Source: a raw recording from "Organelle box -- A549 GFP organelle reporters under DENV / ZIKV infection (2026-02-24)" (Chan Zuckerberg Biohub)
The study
Live A549 human lung adenocarcinoma cells, each well carrying one GFP-tagged organelle marker, were imaged in 3D every 6 h on a spinning-disk confocal, either uninfected (two wells) or infected with Dengue or Zika virus. The collection allows organelles to be compared across these conditions.

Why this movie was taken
It is one of 9 Zika fields (well D2) with this marker; fields may overlap and are not independent replicates. Left: GFP-TOMM70, marking the mitochondrial outer membrane, as a maximum projection that may not span the full cell depth. Right: label-free phase, one plane of a volume reconstructed from brightfield. There are 4 frames, at 0, 6, 12 and 18 h after the first; filming began a few hours after virus was added (exact delay and dose not given). Scale 0.352 µm per pixel. Fluorescence is shown with fixed contrast and gamma 0.7, and the brightest parts can saturate; bleaching, drift and focus are uncorrected. No channel reports which cells are infected, and cells can move, divide or detach unseen between frames. The field was not chosen for what it shows.

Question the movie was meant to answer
Do the distribution, shape or brightness of the mitochondrial signal, and the cells' appearance in phase, change over 18 h in a Zika-exposed well, and how does this compare with the uninfected and Dengue wells?

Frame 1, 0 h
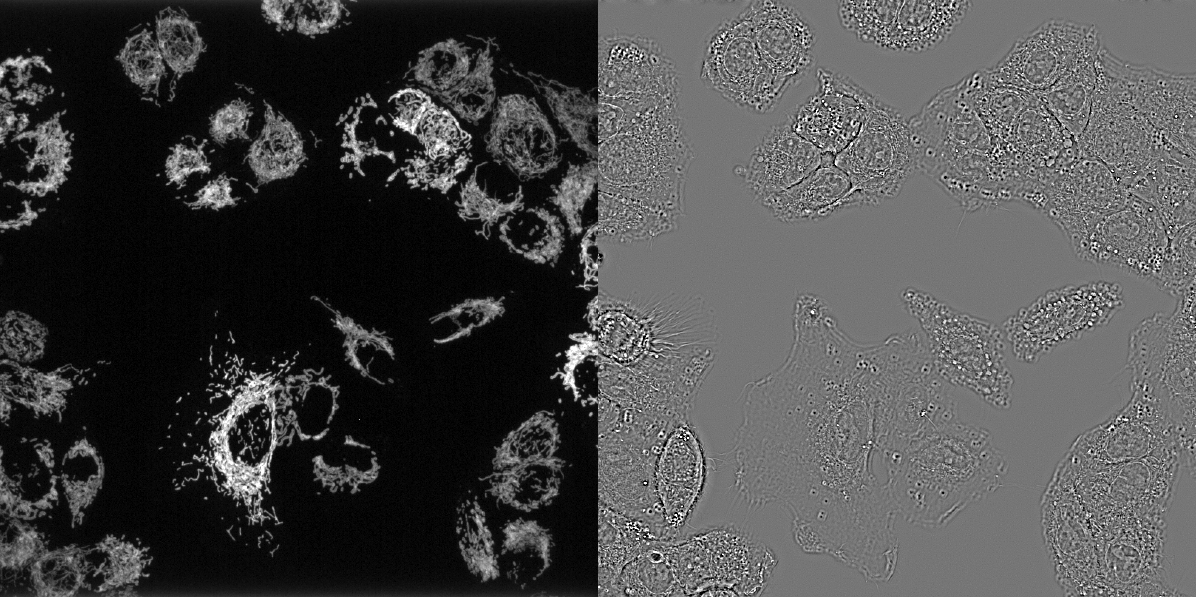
These A549 lung epithelial cells are growing as flat islands with open ground between them, each cell carrying a mitochondrial network marked by GFP-TOMM70, an outer-membrane receptor that helps bring proteins into the organelle. Fusion, fission and transport along microtubules normally keep remodelling this network. Zika replicates on remodelled ER membranes, which lie close to mitochondria. In other studies, flavivirus infection has either elongated or fragmented mitochondria, depending on virus and cell type, and TOM70 has been linked to antiviral signalling through MAVS. The experiment asks whether such remodelling appears here over 18 h.

At this first time point, a few hours after virus addition, most cells look well attached, with spread margins and intact island contacts. Their mitochondria are mostly threads and short rods gathered around nuclei, which appear as unlabelled ovals. The networks already differ: one broadly spread cell has a dense perinuclear mass with separate short mitochondria scattered toward its edge, while two narrow solitary cells align theirs along the long axis. One compact cell at an island edge trails fine fibres, probably retraction fibres. Brightness varies severalfold between neighbours, probably reflecting tag expression as well as mitochondrial mass and cell thickness. None of this identifies infected cells; it is the baseline.

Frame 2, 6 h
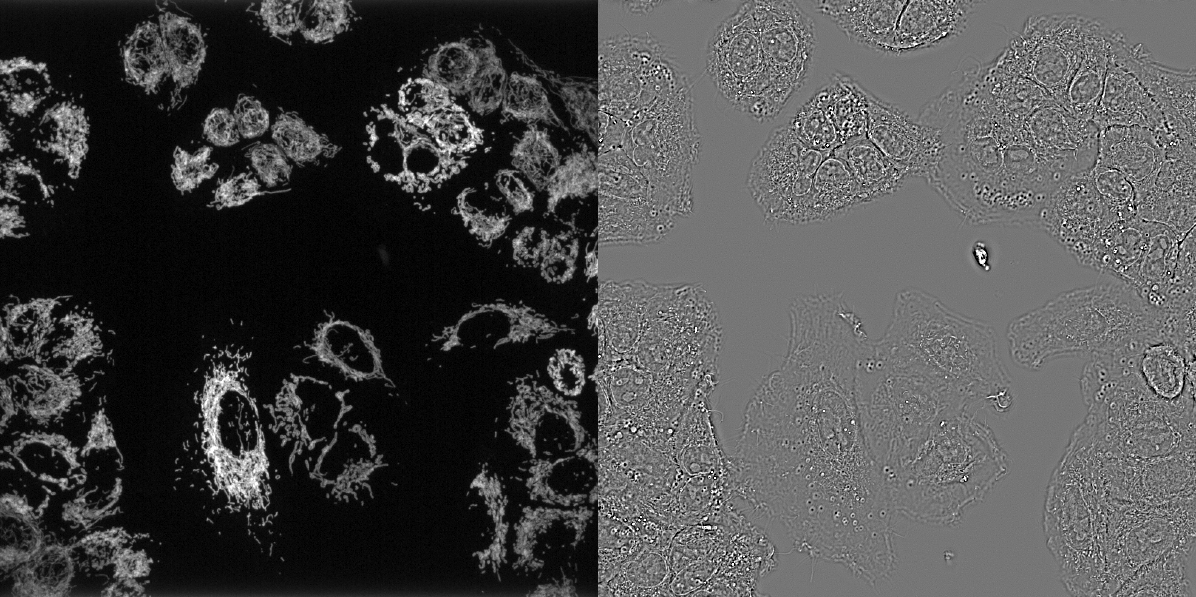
The cells are mainly spreading and probably dividing, with little sign of distress. The two narrow solitary cells, compact and full of vesicles at 0 h, have flattened and now touch neighbours; their mitochondria have opened from tight lengthwise bundles into networks around clear nuclei, as expected when the organelles follow the microtubules of a spreading cell. In the small four-cell cluster, two of the mitochondrial masses are now pairs of smaller ones, suggesting two divisions between frames. A third cell there has several small nucleus-like ovals beside a single mitochondrial mass, so it may be multinucleate. The compact cell with retraction fibres is gone, and spread cells with two networks occupy its place. It may have been rounded for mitosis, though movement could also explain this. In the right-hand island another cell is now compact, its mitochondria in a ring; it too may be near mitosis or detaching.

The broad, bright cell already held most of its mitochondria in a perinuclear sleeve, and its outermost share has shrunk further: signal more than 6 µm from the sleeve falls from about 6% to 3% of the cell's total. This could be inward transport, fusion or the cell changing shape; one cell cannot tie it to Zika. Elsewhere mitochondria remain threads and rods, without general fragmentation or collapse. A small refractile body in open ground may be cell debris, but its origin was not seen.

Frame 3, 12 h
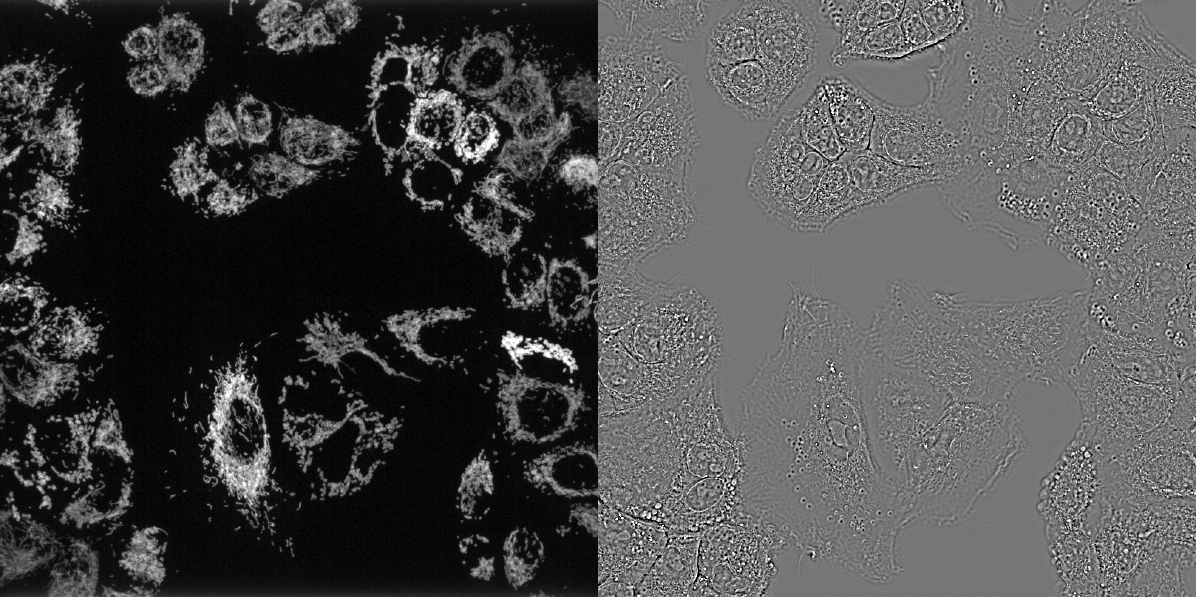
The cells are still migrating, joining islands and probably dividing, while mitochondrial shape diverges between neighbours. The spread cells in the centre have closed the gap to the right-hand island. In two of them, mitochondria that ringed or arched over the nucleus are now a fan with a long tail and a crescent to one side, probably following microtubules as the cells repolarised. The upper-left island has gone from two mitochondrial masses to three, with a new cell border, suggesting another division.

Short mitochondria now appear in both the left and right islands. In the lower part of the left island, networks that were connected at 6 h have broken into separate beads and stubby rods around their nuclei. Several right-hand cells carry shorter rods and dots, and one has a very bright crescent of short, thick mitochondria; it may be the compact ringed cell of 6 h, or the equally bright cell at the field edge at 0 h. Neighbours keep long threads, so fragmentation is not field-wide.

At the lower right, edge cells that were flat at 6 h have drawn together into compact, vesicle-filled bodies, opening a gap beside them. The narrow cells at 0 h looked similar and later spread, so this contraction need not mean death. The vesicles along the upper-right island's free edge, present since 0 h, remain packed there; they could be lipid droplets, endolysosomes or vacuoles. Infection, stress or division could explain these differences. The broad, bright cell keeps its perinuclear sleeve, with little further inward shift.

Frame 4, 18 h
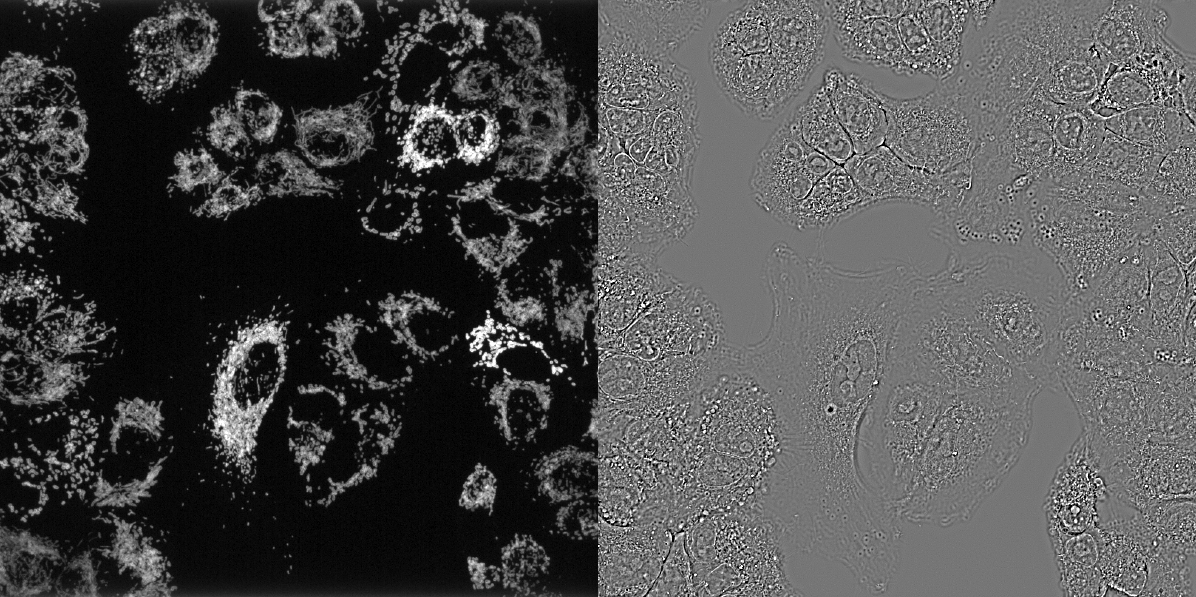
Mitochondria have shortened in many cells while some neighbours keep long threads, suggesting a cell-by-cell shift toward fission or reduced fusion. Across the field, separate pieces per mitochondrial area rise by about a fifth over these 6 h. The upper-left island shows this most strongly, its fine networks replaced in at least two of its three cells by scattered dots. In the broad, bright cell the threads radiating from its perinuclear sleeve are now mostly short rods, their mean length outside the sleeve falling from about 2.9 to 2.2 µm, and the outermost share of its signal shrinks again. In the very bright cell of the right-hand island, the packed crescent has opened into separate dots and thick short pieces around a nucleus. The lower left island stays broken into beads. The cluster above the gap still has long threads and sharpness is steady, so focus loss is an unlikely cause.

In the central cells, the fan with its tail has become a crescent of short rods cupping the nucleus, and its neighbour's crescent has extended further around its own. The 12 h shapes were therefore transient, probably tied to cell movement.

Most cells remain spread and attached, without widespread rounding or loss. The exception is at the lower right, where an edge cell remains contracted, now with large refractile vesicles and a still open gap beside it; it may be stressed or dying. Zika, other stress, imaging light or cell-cycle state could drive the shortening, and this field alone cannot separate them.

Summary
GFP-TOMM70 marks the outer membrane of a mitochondrial network that fusion, fission and microtubule transport normally remodel as A549 cells move and divide. At 0 h most cells were spread in islands, with threads and short rods around their nuclei. By 6 h the solitary narrow cells had flattened and their mitochondria had opened around the nuclei; paired small networks suggested divisions. By 12 h cells had joined across the gap, central networks had shifted to one side of their nuclei, and cells in the left and right islands carried beads and short rods, while a few lower-right edge cells contracted. At 18 h short pieces were more common still, most strikingly in the upper-left island, yet other cells kept long threads. Apparent divisions and continued attachment argue against widespread acute toxicity. The shortening is consistent with more fission or less fusion, but neither event was seen directly.

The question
The movie answers this partly. Shape changes most: separate pieces per mitochondrial area rise by about 40–70% over 18 h, depending on the segmentation, chiefly after 6 h. Distribution changes cell by cell, as in the broad cell and the repolarising central cells. Whole-field signal rises by about a quarter, but brightness within mitochondria is nearly flat, so the rise mostly reflects cells covering more ground; saturation, thickness and focus limit that reading. In phase, cells spread, join islands and probably divide; a few lower-right cells contract and fill with vesicles, without widespread rounding or loss.

In comparison, the same shape measure rose by about 0–35% in three uninfected fields, 3–12% in one Dengue field and 14–23% in a second Zika field. This field therefore shortened more than those controls, but the second Zika field lies within their range. Signal also rose as cells spread in the uninfected fields, and one-sided mitochondrial crescents, edge vesicles and compact granular cells occur there too. In other work Zika fragmented mitochondria in retinal cells at 48 h (PMC7381349). Here infection status is unknown and few fields were compared, so the shortening is compatible with Zika but cannot be assigned to it.

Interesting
First, shortening is strongly patchy: an island of three cells turns from threads to dots while the cluster beside it keeps its threads. Neighbours share medium and light, so a difference within cells, such as infection, cell-cycle state or tag level, is a better candidate than a field-wide cause. The patchiness is clear, its cause unknown; viral-antigen staining of the same cells at the end would test it.

Second, the broad cell's mitochondria, mostly perinuclear from the start, withdraw further: signal more than 6 µm from the sleeve falls from about 6% to 3% by 6 h and to under 2% by 18 h, although phase still shows a wide cell body. This weakens simple contraction as the cause and could mean inward transport or loss of peripheral mitochondria. It is one cell and a small share of its signal; minute-scale imaging with labelled microtubules would test it.

Third, some of the brightest cells carry thick, separate pieces at 18 h. Bright cells in uninfected wells also have thick or clumped mitochondria, so high tag expression may contribute. It is not sufficient, because the bright upper-right pair still had networks of threads at 0 h. Comparing tag level with shape in uninfected cells, alongside an untagged mitochondrial marker, would help.

